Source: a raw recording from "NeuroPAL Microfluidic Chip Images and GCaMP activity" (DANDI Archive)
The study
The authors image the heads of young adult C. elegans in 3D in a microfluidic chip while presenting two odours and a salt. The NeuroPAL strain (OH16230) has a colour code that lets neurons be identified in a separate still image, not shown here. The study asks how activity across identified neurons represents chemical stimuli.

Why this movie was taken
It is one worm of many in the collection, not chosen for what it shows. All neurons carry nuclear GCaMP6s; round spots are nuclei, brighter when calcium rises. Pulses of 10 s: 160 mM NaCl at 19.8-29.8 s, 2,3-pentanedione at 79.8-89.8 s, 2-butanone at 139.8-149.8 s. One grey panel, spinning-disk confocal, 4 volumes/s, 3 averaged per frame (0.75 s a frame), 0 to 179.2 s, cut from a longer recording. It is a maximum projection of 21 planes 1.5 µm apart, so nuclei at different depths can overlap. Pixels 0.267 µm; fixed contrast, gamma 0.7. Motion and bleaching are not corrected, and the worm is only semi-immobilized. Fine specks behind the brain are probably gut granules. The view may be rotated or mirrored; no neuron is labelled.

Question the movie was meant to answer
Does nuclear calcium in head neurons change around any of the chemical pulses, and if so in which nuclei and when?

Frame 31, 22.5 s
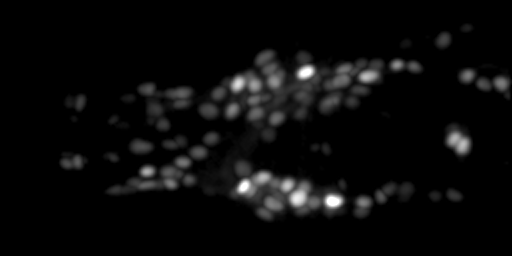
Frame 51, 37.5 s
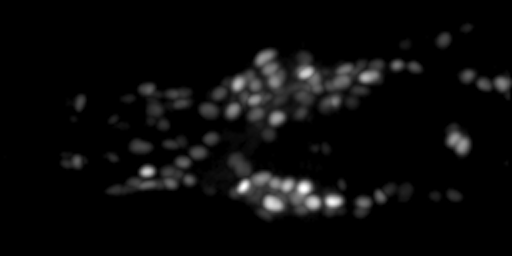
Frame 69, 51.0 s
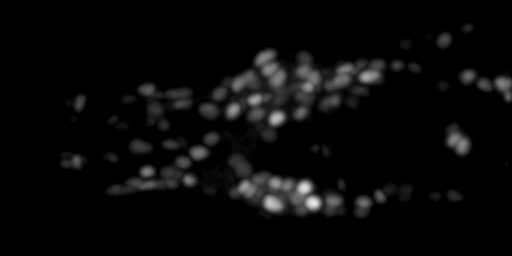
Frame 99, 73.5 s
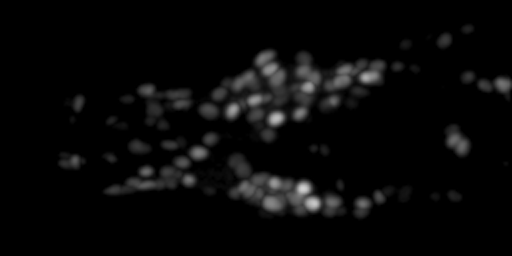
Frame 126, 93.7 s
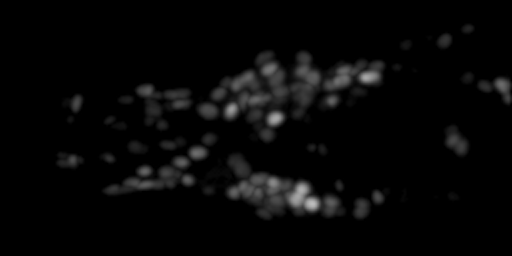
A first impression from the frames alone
One neuron rises at salt onset and again after pentanedione removal, with no clear change around butanone. Seen: the nucleus is dim at 20.2 s, among the brightest at 22.5-25.5 s, dim by 35.2 s, and bright again at 91.5-93.7 s, just after pentanedione ends. No equally strong partner appears in the opposite cluster. The two rises happen in opposite network states, so state alone does not explain them. Established: ASEL is a salt-on cell, and other work reports ASE responses to benzaldehyde removal (PMC4577979). Inference: one taste neuron may report salt increase and removal of one odour through a relay, in an odour-selective way. Earlier notes record similar double responses in three of four other worms.

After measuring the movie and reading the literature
Salt-responding nucleus also brightens when one odour leaves
In this one worm a spot among the head neurons lit up when salt arrived and again, less strongly, when one odour was washed away; most other worms show something similar, but usually not limited to that odour, and the cell was never identified.

The tests that would settle this cannot be run here: naming the cell from the NeuroPAL still, separating nuclei in 3D, buffer-to-buffer switches, repeated pulses, and worms lacking AWC or its peptides. The one part of the interpretation that other movies can test, odour selectivity, came out against it.

The observation itself holds, as one event in one worm. A nucleus position in the lower ganglion brightens about 1.2 s after nominal salt onset and about 1 s after pentanedione leaves, the second rise about a third as large. That step is four times the largest in the quiet periods, and nothing else in the head brightens as much. After drift correction the two changes coincide to about a pixel. Averaging, excerpting and bleaching cannot produce this, but the projection could merge two stacked nuclei, and X is not resolved by automatic detection. A partner is absent at pentanedione removal; at salt onset a saturated nucleus could hide one.

In five other worms, a salt-on position rises at pentanedione removal clearly in two, weakly in one, not in one, and is masked in one. Only other3 shares the full pattern. In three of five a salt-on position also responds to butanone, twice at removal and once at onset. So a salt-on neuron with a variable odour-off response is the most the counts allow. ASEL is a reasonable name, given its published response to benzaldehyde removal, but it is inferred.

The relay is undecided. In this worm, eight detected nuclei fell during pentanedione and none rebounded while X rose. Among them is a mirrored pair that behaves like AWC and does rebound after butanone, when X does not rise. That speaks against an AWC rebound driving this event. But in other3, other4 and other6 an OFF nucleus does rebound together with the salt-on rise, as a relay predicts. The butanone-off events in other4 and other2 are ambiguous, because one falling nucleus rebounds in each. The OFF cells are unlabelled, and nuclear calcium need not track release.

The nearest paper I opened is Leinwand et al. (PMC4577979), which reports the same kind of response with another odour and already notes that not every odour recruits ASE. ASEL can also respond to falling glucose without normal synaptic release. What remains new is a possible extension to pentanedione. The source papers could not be read and may plot it. I rate this a real but mostly known kind of response, with one event worth checking by labelling X and the two OFF cells.

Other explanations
1. Two nuclei stacked in depth, one salt-on and one odour-off (AWB- or AWC-like), about 25%. For: maximum projection of a crowded cluster; X is not resolved as a separate automatic peak; in other4 only one of two adjacent salt-on cells has the odour-off rise. Against: centroids about 1.3 px apart with similar widths; a similar overlap in other3.
2. Another salt-on chemosensory neuron (ASH, AWB), about 15%. For: 160 mM NaCl is also an osmotic step (established); in other3 the two salt-on nuclei lie in opposite clusters. Against: nothing in the upper cluster rises at PD removal here.
3. Spontaneous event or state coincidence, about 5% for this worm. Against: four times the largest quiet step, 0 matching rises at 63 null times for the nearest detected peak, which is a neighbour and so only indirect. For, in other worms: other5's salt-on position has spontaneous rises (null rate 0.143) and other3's peak nearest X2 0.095.
4. Flow, pressure or valve-switch response, about 4%. For: no buffer control. Against: X gives no clear rise at PD onset or at either butanone switch.
5. Motion, focus, bleaching or display artefact, about 1%. The 0.75 s averaging and excerpting cannot create a rise confined to one nucleus; the projection can merge two nuclei (rival 1).

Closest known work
Nearest: PMC4577979 (opened), Leinwand et al. 2015. Same: ASE neurons, including ASEL, rise on removal of an attractive odour (benzaldehyde), and ASEL is salt-responsive. Differs: 2 min benzaldehyde, left and right ASE similar, mean peak 5.46 s (3.2 s here), response reduced without AWC and needing AWC insulin peptides. It already states that isoamyl alcohol does not recruit ASE, so odour selectivity is not new.
PMC10503759 (opened): ASEL rises when glucose falls, also in unc-13 mutants. Same: ASEL OFF response to a non-salt chemical. Differs: sugar.
PMC12324235 (opened): both AWC neurons respond to 2,3-pentanedione and butanone. Differs: not about a salt neuron.
PMC6333676 (search result only, not opened): ASEL/R and NaCl changes.
Left as new, if X is ASEL: the odour (2,3-pentanedione), a 10 s pulse, and one event with no OFF-cell rebound.

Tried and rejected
- Odour selectivity: failed in 3 of 5 other worms.
- AWC relay: absent at PD removal here, compatible in other3, other4 and other6; not decided.
- 'Unpaired' at salt onset: not decidable (saturated nucleus near the mirror position).
- My first claim that other4 supports a dissociation is narrowed: its OFF cell stays low after butanone but rebounds after PD, and another falling nucleus rebounds after butanone.
- Automatic nucleus lists miss X and other2's exact centre, so they give background rates only (2.5-5.2% of nuclei rise comparably at random times).
- The 0.246 'away from events' step in a check is probably leakage from the salt response; a check replaces it.
- First registration script failed, rerun as a check.
- other2 cannot test PD removal; the other6 OFF candidate at (189,120) followed network state and was dropped.

